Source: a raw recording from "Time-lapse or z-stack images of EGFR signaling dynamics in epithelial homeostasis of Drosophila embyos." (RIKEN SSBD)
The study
Confocal movies of Drosophila embryos from about stage 10-12 onward, made to ask how EGFR-ERK signalling and contact with the vitelline membrane bear on epithelial integrity. Some embryos were left intact and others wounded by infrared laser.

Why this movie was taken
It follows ERK activity and myosin together in the epidermis of one living embryo (about stage 11, inferred) after an infrared pulse (150 mW, 0.5 s). Imaging reportedly began right after the pulse; its exact time and position are unknown. No Egfr mutation is mentioned. Top: Sqh-mCherry (myosin II light chain, grey), maximum projection. Bottom: same field, ERK FRET sensor as smoothed YFP/CFP ratio, about 3-12 µm under the detected surface; blue 0.70 (low) to red 1.40 (high), brightness is YFP. Channel identities are inferred. Stacks of 21 planes, 1 µm apart; 43 frames, every 5 min, 0-210 min from the first frame; 0.125 µm/pixel. Three black frames are missing files. Mitotic Cdk1, bleaching, depth and autofluorescence also affect the ratio; dim regions and the embryo's rim are unreliable. There is no drift or bleaching correction.

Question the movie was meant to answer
Do ERK activity and myosin distribution change in the epidermis after a laser wound, and if so where and when?

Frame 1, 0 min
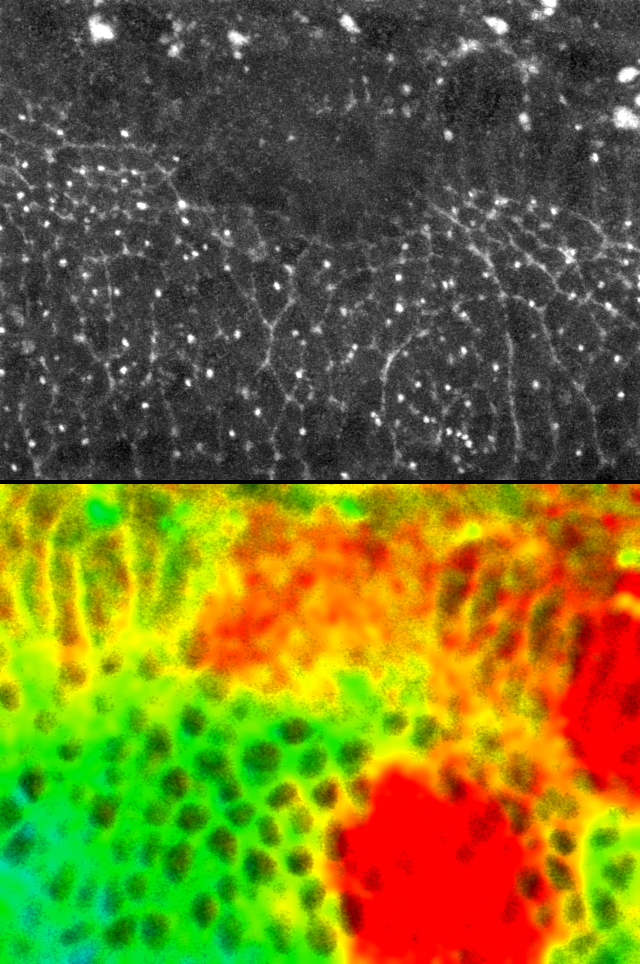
The epidermis of this embryo is a single-layered epithelium whose cells are held together by adherens junctions. Myosin II pulls on actin there and, when enriched along aligned junctions, forms tension-bearing cables. ERK, often switched on by EGFR, carries survival and behavioural signals. In other epithelia, wounding triggers ERK activation in neighbouring cells and a contractile myosin cable at the margin; this movie asks whether, where and when either occurs here.

Already at the first frame, ERK activity appears uneven. Most nucleated cells report a low to moderate ratio, but a patch roughly 25 µm across saturates the scale, and another high area lies at the embryo's flank, where the reading is less reliable. The sensor is dim in nuclei, so it probably reports mainly cytoplasmic activity. Sqh outlines a junctional network with several longer, brighter lines, one curving beside the saturated patch, plus scattered puncta of uncertain identity. A neighbouring region has little junctional myosin and no clear nuclei, with a moderately high ratio; it could be damaged epidermis, or tissue out of the imaged layer. The patch could be an early wound response, developmental ERK signalling or a group of mitotic cells. With no pre-pulse frame, only its later behaviour can help separate these.

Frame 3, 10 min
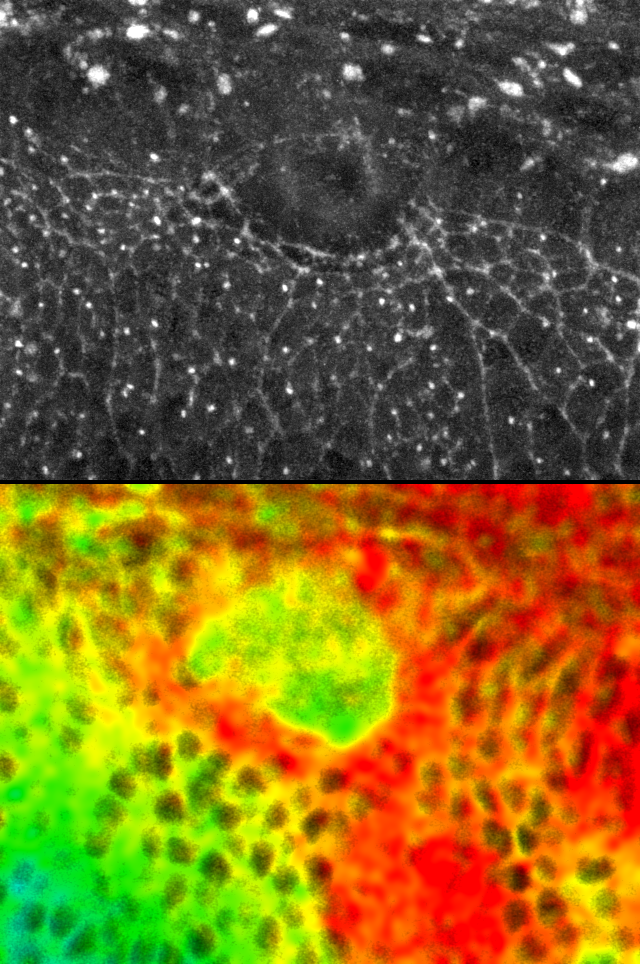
The epidermis now has a discrete wound, and the surrounding cells are reorganising myosin and raising their ERK reading at its edge. Sqh has gathered into an almost continuous arc along one side of the gap and at both corners, with only a faint line opposite. This is probably a supracellular actomyosin cable beginning to assemble, which would pull the margin inward. The gap, roughly 25 by 20 µm, contains no clear nuclei and its ratio has fallen with a sharp border. It probably holds dead cells, debris or exposed deeper material, so the drop need not mean ERK was switched off in living cells. It lies in the myosin-poor region noted earlier, supporting damage there.

Cells along the near margin have raised their ratio by about 0.15-0.2 since 0 min, against only 0.03-0.04 in epidermis about 25 µm away. So local a rise fits wound-induced ERK activation, which in older embryos appears around laser wounds within 15 min (PMC3226689). One flank shows a high ratio for several cells, but it was already near the top of the scale at 0 min and has barely changed, so its breadth is not evidence of a wider wound response. The saturated patch has partly faded, with few nuclei visible inside it; a mitotic Cdk1 contribution remains plausible.

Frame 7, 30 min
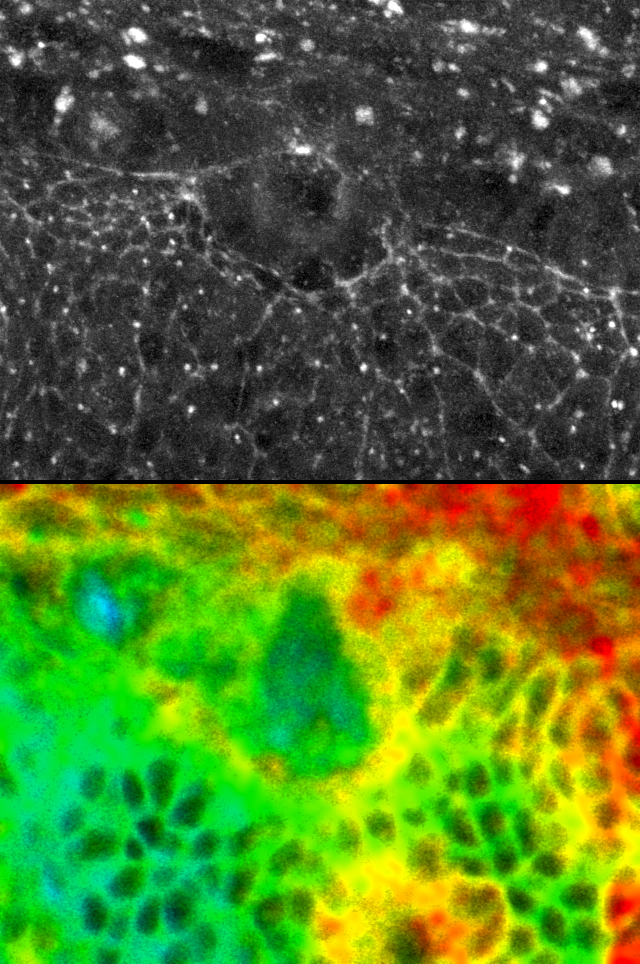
The cells around the wound keep a local ERK excess while the ratio of the whole field falls, and the myosin margin persists without yet closing the gap. Between 10 and 30 min the rim, about one cell row wide, drops from about 1.35 to 1.1-1.2, but epidermis about 8 µm farther out drops nearly as much. The rim therefore still stands roughly 0.1 above its neighbours. The absolute decline mixes any local decay with tissue-wide change or bleaching, so it does not show that the wound response is ending. Continued activation fits older embryos, where phosphorylated ERK around wounds peaks near 30 min (PMC3226689).

Sqh adds a short bright segment on the previously faint far side from 15 min and still marks the near margin unevenly. Junctional lines converge on the corners and pull the outline angular, suggesting tension shared with neighbouring cells. The myosin-bounded opening has not clearly shrunk, so the narrower low-ratio core is not proof of closure; cytoplasm or cells may occupy the intermediate-ratio zone beside it.

Nuclei reappear around and within parts of the fading high-ratio patch, as expected of cells leaving mitosis, though a focal shift could also reveal them. A small low-ratio body of unknown identity appears just beyond the far margin at 25-30 min.

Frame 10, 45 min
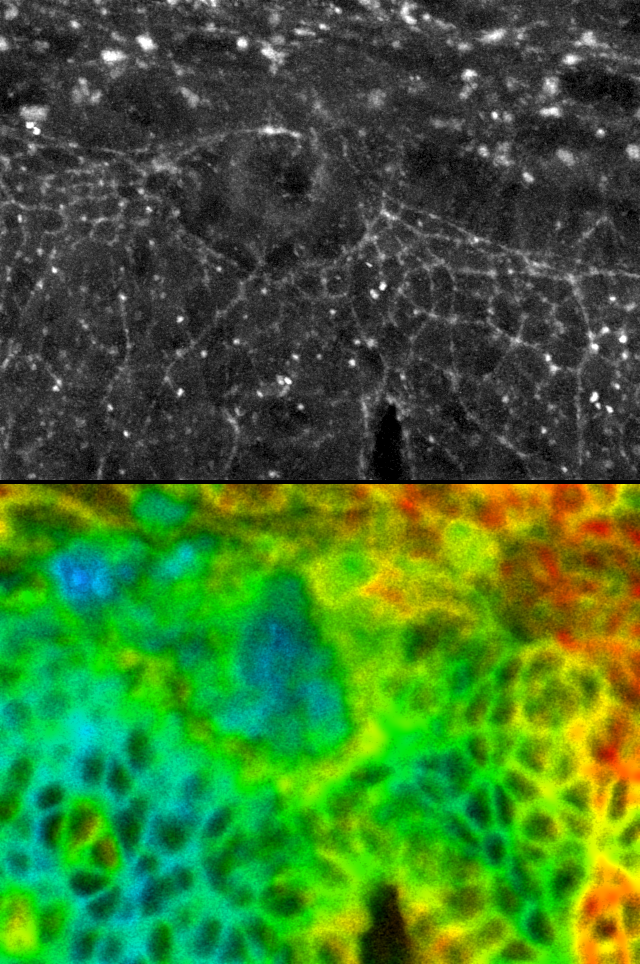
The epidermis is still holding the wound open, while a separate invagination probably begins nearby. A dark slit appears within the former high-ratio patch by 35 min, enters the Sqh projection by 40 min and then lengthens, with faint myosin along its sides. A lumen running inward fits this, perhaps a tracheal pit: ERK is known to be phosphorylated in tracheal placodes before they invaginate (PMC6707767). A groove or tear is possible. The slit weakens the mitotic explanation of the patch and favours developmental ERK activity.

Wound-edge cells keep a ratio excess of about 0.1 over epidermis a few cells away, while ratios sink across most of the field, so the local wound response has outlasted the general decline so far. Sqh links the far-side bright segment to one corner but fades along parts of the near margin. The opening keeps roughly its 25 by 18 µm span, so any contraction is probably balanced by surrounding tension.

Far from the wound, two neighbouring cells raise their ratio about 0.15 above the surrounding low-ratio cells by 40-45 min. Both keep intact, sensor-poor nuclei, which argues against mitosis and for ERK activation in interphase. They could be precursors such as sense-organ or oenocyte cells, which use local EGFR signalling at about this stage (PMC5536354), though nothing here marks their fate.

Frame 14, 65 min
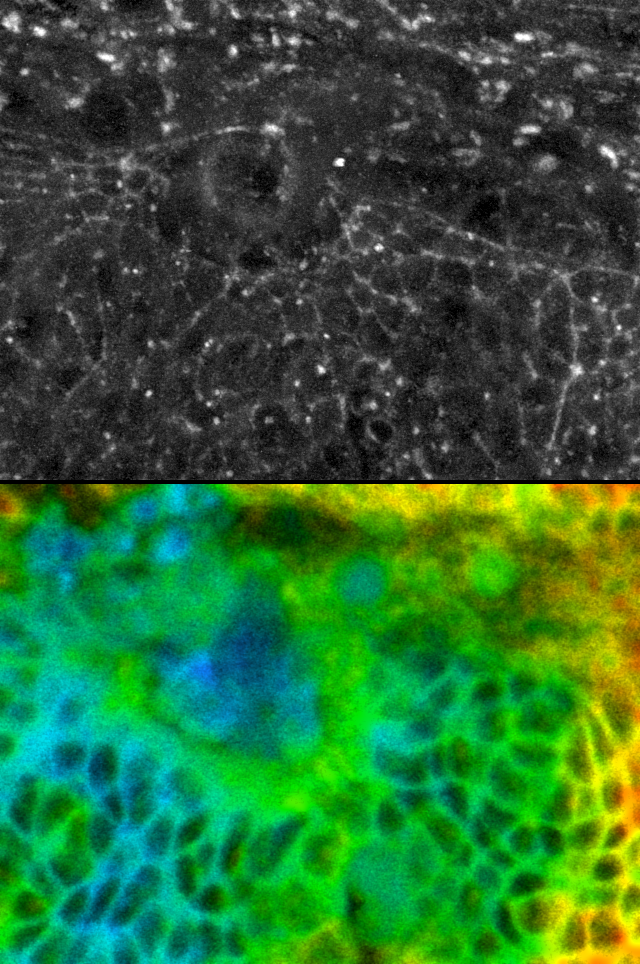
The epidermis closes the nearby opening quickly while the wound stays open. The slit narrows sharply by 50 min, when a short Sqh bar lies across its tip, and by 65 min it is almost gone, with a small myosin ring, about 3 µm wide, beside it. This fits apical constriction of an invaginating pit or resealing of a groove; tissue moving out of the section remains possible. A large nucleus-free body now adjoins it, perhaps a rounded mitotic cell, as constriction is followed by mitosis in tracheal pits (PMC6707767), but its modest ratio gives no support for high Cdk1.

At the wound, the corners may have drawn slightly closer, but the opening persists. The near-margin Sqh becomes patchier, arguing against a strengthening cable. A diffuse Sqh ring inside the gap is clearer, possibly contractile deeper tissue or debris. Several low-ratio bodies, about 4-6 µm across, have gathered just beyond the far margin. They could be hemocytes drawn to damage, or extruded or dying cells; neither label marks their identity.

Rim cells now keep only about 0.05 of ratio excess, so the local response is fading. Flank cells also fall, so part of the decline is not wound-specific. The distant high-ratio pair has weakened but still shows its nuclei about 30 min after it appeared, too long for one mitosis; a temporary ERK rise fits better.

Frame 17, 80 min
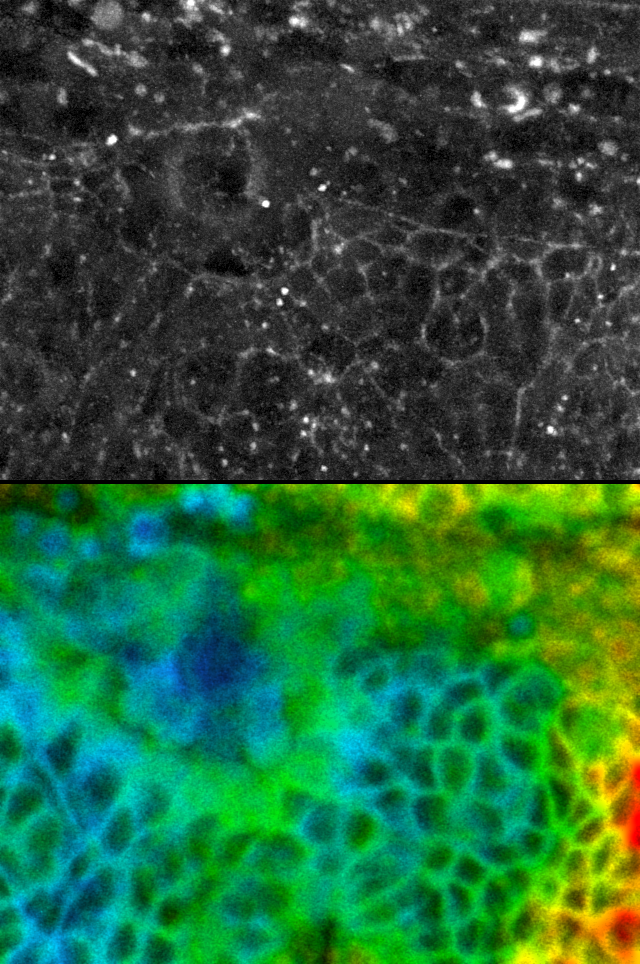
The epidermis is still failing to close the wound: its edges are not drawing together, and the opening remains roughly 24 by 19 µm while the surrounding tissue shifts with it. Sqh persists as a thick far-side segment at 80 min, whereas the near margin stays thin beside a small dark gap. This uneven cable probably cannot overcome the surrounding pull. The diffuse Sqh ring inside the opening stays about 11 µm wide, so it is not acting as a closing purse string, which favours deeper tissue or debris.

Cells away from the wound continue to lower their ERK ratio, and the near rim now keeps only a weak excess. Flank cells with saturated readings reappear from 70 min, partly as tissue moves into view; bleaching has not made high ratios unattainable, though the rim is unreliable.

The nearby invagination widens again slightly at 75-80 min as a short slit, so its closure was not final, unless a small shift has brought it back into the section. The neighbouring nucleus-free body gives way to nucleated tissue, consistent with mitotic exit or a changed section.

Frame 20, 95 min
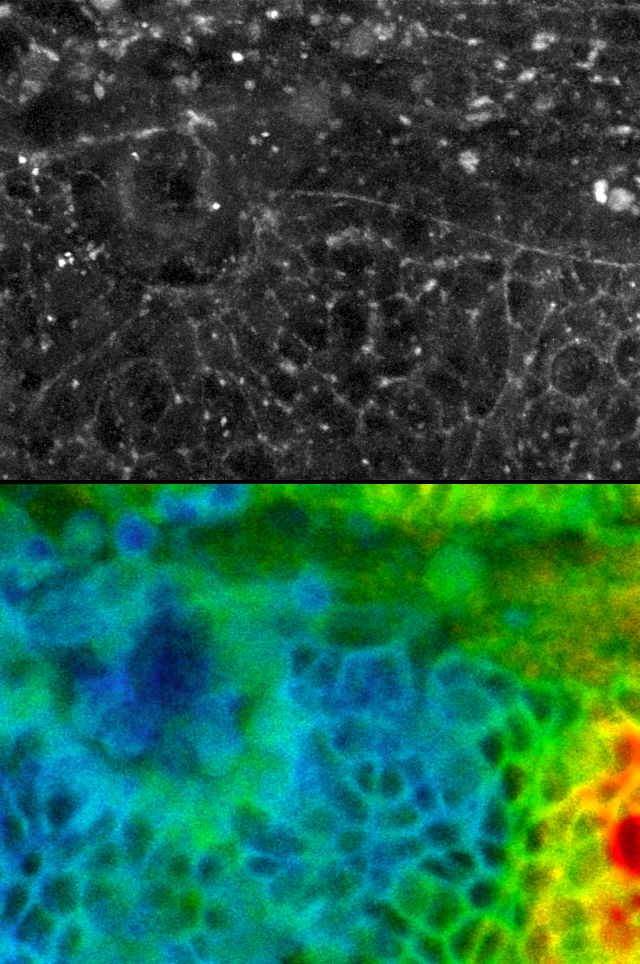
A cluster of epidermal cells beside the wound is probably dividing nearly together, as mitotic domains do in embryos of this age. At 80 min these cells have clear sensor-poor nuclei. By 85 min several lose them and become larger, evenly filled bodies, more so at 90 min, as expected when the nuclear envelope breaks down and cells round up. At 95 min a closely spaced pair of small nuclei appears among them, probably daughters, though some bodies remain nucleus-free and a focal shift could contribute. Short bright Sqh bars here could be cytokinetic furrows or new junctions.

These cells' ratio falls rather than rises, so Cdk1 looks an unlikely explanation for the earlier high-ratio patch.

The wound stays open, about 20 µm across, while shifting with the tissue. Its far-side Sqh persists, and a smooth myosin line, about 40 µm long and continuous at 90 min, runs from near one corner along the epidermal border, probably under tension. The rim's ratio excess has nearly gone. High-ratio flank cells occupy more of the field, largely through tissue movement.

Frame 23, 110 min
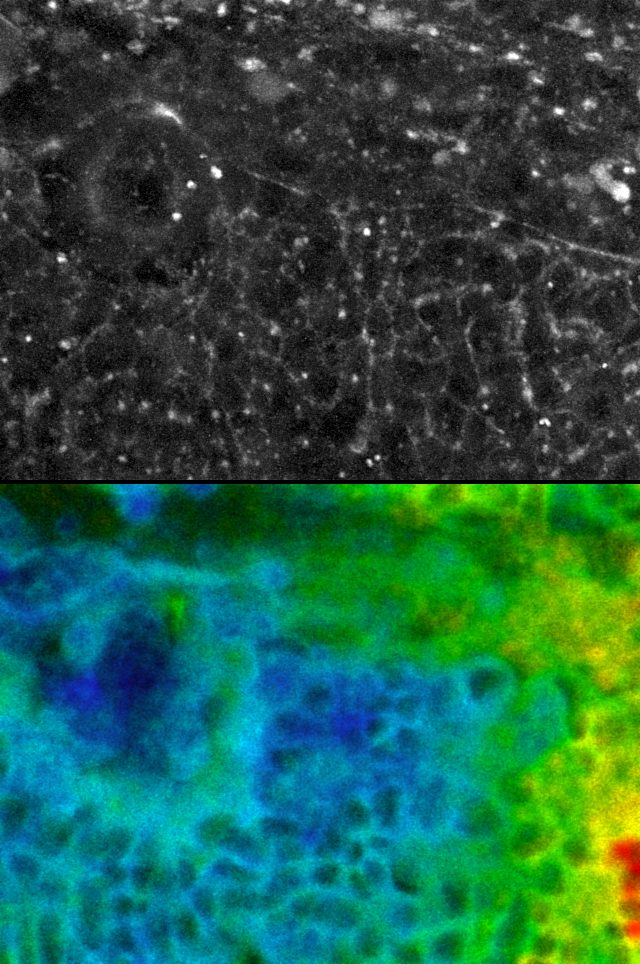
The wound-edge cells are redistributing their myosin rather than assembling a complete closing cable. At 95 min a long, straight Sqh line still spans the far side; over the next 15 min it shortens to a bright streak that curves over the opening, and the near margin becomes hard to follow. The line along the epidermal border separates into staggered segments by 105 min, although Sqh still marks most of its length, so this border is being remodelled more than lost. The opening remains about 20 µm across, and its diffuse Sqh ring does not shrink.

The dividing cluster now contains more small, closely packed nuclei, supporting completed divisions. Sqh-rich junctions align roughly perpendicular to the border there, perhaps developing compartment boundaries or junctions remodelling after division.

Rim cells settle toward the ratio of their neighbours, with no second ERK wave. A narrow high-ratio wedge, about 5 µm long, appears inside the opening from 105 min; its isolation in a dim region suggests debris or autofluorescence more than ERK signalling.

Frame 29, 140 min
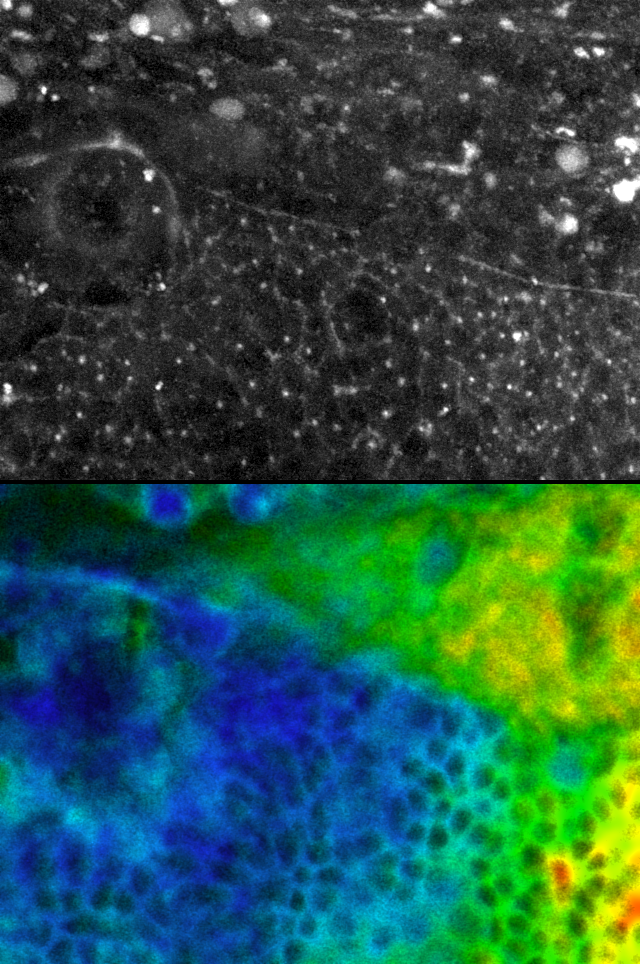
The wound margin gathers its myosin into a longer arc without closing. By 140 min a thin Sqh arc runs from the far side down the flank facing the epidermis, beside a dark cleft that appears there around 125 min. Rim tissue is probably separating from the material inside. The opening stays about 18-20 µm across and its inner Sqh ring holds its width, so any pull probably remains balanced.

Elsewhere the epidermis becomes a tighter field of small nuclei, while many Sqh junctional lines give way to scattered bright dots, possibly midbody remnants of the recent divisions or apical myosin foci. The Sqh line along the border grows straighter, still in two segments. The high-ratio tissue beyond it lacks small nuclei and is probably amnioserosa, which makes this line a likely leading-edge cable.

Epidermal ERK ratio keeps falling near the wound with no second rise, though bleaching may contribute. A saturated spot travels with the tissue, favouring a local cell property.

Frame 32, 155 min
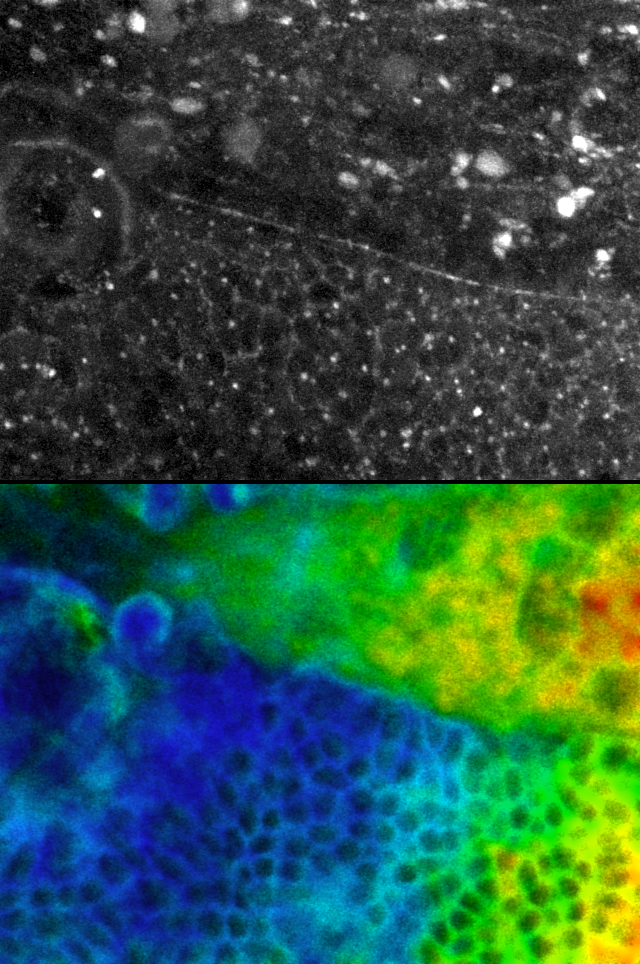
The epidermis is now joining up its leading-edge cable rather than building a closing wound cable. The two Sqh segments along its border with the probable amnioserosa join by 145-150 min into a nearly straight line about 60 µm long, which remains at 155 min. Such a line suggests actomyosin tension shared by many cells, as known from dorsal closure. Large sensor-poor areas in the tissue beyond, probably big nuclei, strengthen the amnioserosa reading.

At the wound, the Sqh arc dims after 145 min and the cleft persists, with no sign of closure, though the opening is leaving the field and its width can no longer be measured reliably. Beside its corner, a low-ratio lump becomes a smooth sphere about 7 µm across by 150-155 min, with a low-ratio core inside a higher-ratio shell and a Sqh crescent along one side. A rounding, dying or extruded cell fits, as does a hemocyte, perhaps with engulfed material.

ERK readings stay low near the wound, with no second rise, and high in the amnioserosa. The saturated epidermal spot dims, so its state was not lasting.

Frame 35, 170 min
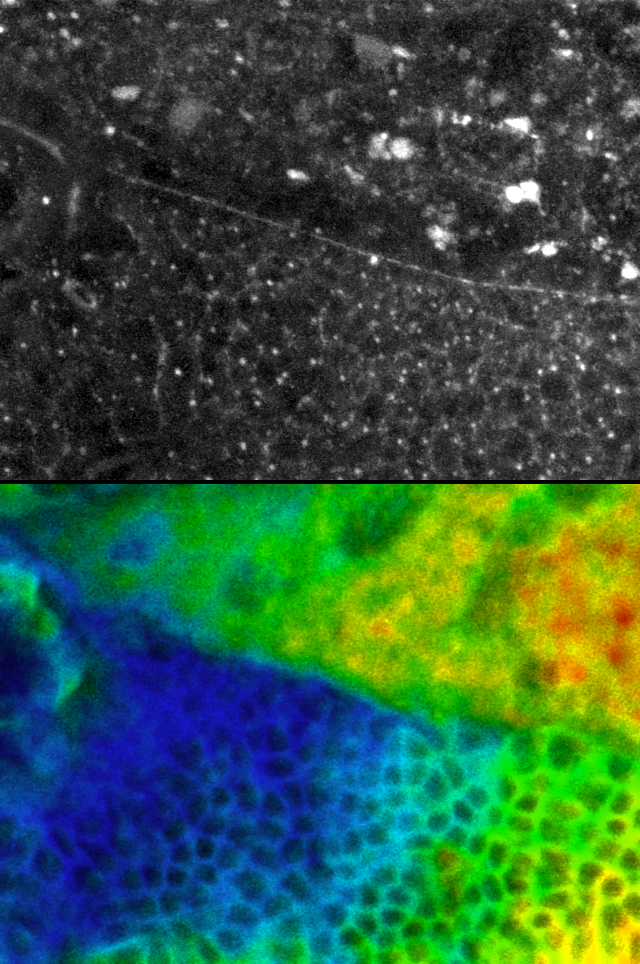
The leading-edge cable holds together while the wound margin again loses continuity. Sqh still forms a smooth, nearly straight line at least 65 µm long between epidermis and probable amnioserosa, so this probably tension-bearing junction seems lasting. At the wound, the Sqh arc thins from 160 min and by 170 min splits into two segments, with no sign of closure in the part still visible. A small Sqh loop and a line about 10 µm long now lie in nearby epidermis, perhaps a constricting pit and a row of aligned junctions or a forming groove.

The sphere beside the wound corner breaks up. At 160 min one cap takes on a higher ratio under its Sqh crescent. By 165 min a Sqh ring about 5 µm wide around a small high-ratio bead occupies its place, and a separate low-ratio, irregular body lies just beyond, in the amnioserosa. By 170 min the ring is gone and the low-ratio body is roughly 10 µm from where the sphere stood. A dying cell that fragments and is partly engulfed fits this, and the departing body could be a hemocyte; at 5 min intervals neither continuity nor identity is certain.

Epidermal ERK ratio stays lowest near the wound and rises along the leading edge away from it, arguing against sustained wound-induced activation.

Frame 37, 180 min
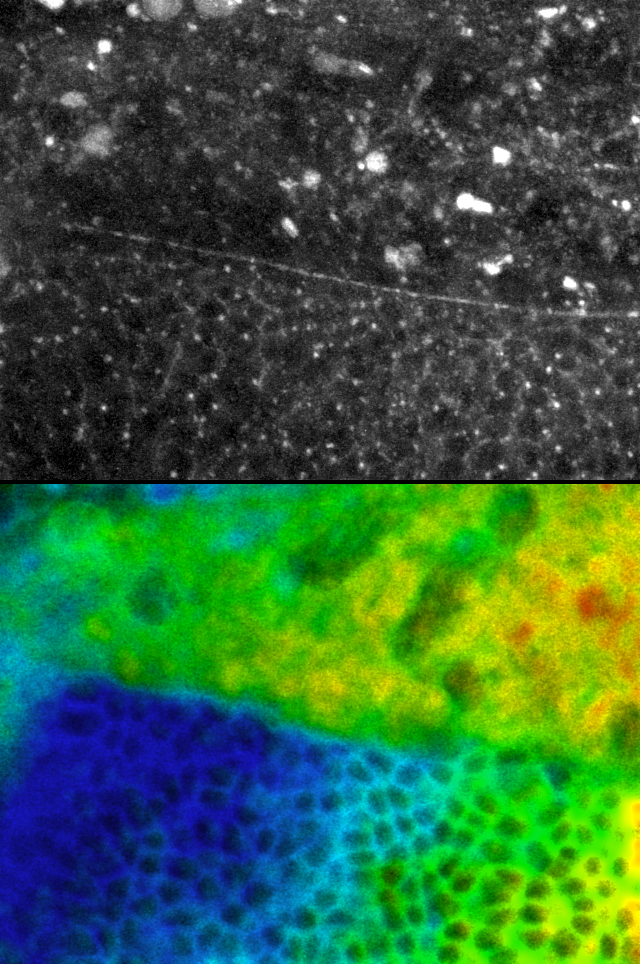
The leading-edge cells keep their cable while the wound passes out of reliable view. Sqh still marks a nearly straight line about 70 µm long, which swings to a slightly flatter course as the tissue shifts. That supports a supracellular cable shared by many cells, probably under tension. Nuclei now appear close to this border in epidermis that looked nucleus-poor at 170 min, probably because the imaged section changed.

At 175 min the two Sqh wound-margin segments and the high-ratio wedge remain. By 180 min all are gone, and the epidermis meets moderate-ratio tissue at a smooth corner. Shift and a new section explain this better than closure in 5 min. The small Sqh loop is already lost at 175 min, so a lasting pit is unproven.

The low-ratio body rounds up at 175 min without advancing. One at the field's edge at 180 min would have moved about 15 µm relative to a nearby nucleus, plausible for a hemocyte, but its identity is uncertain.

Epidermal ERK keeps its gradient, lowest on the wound side.

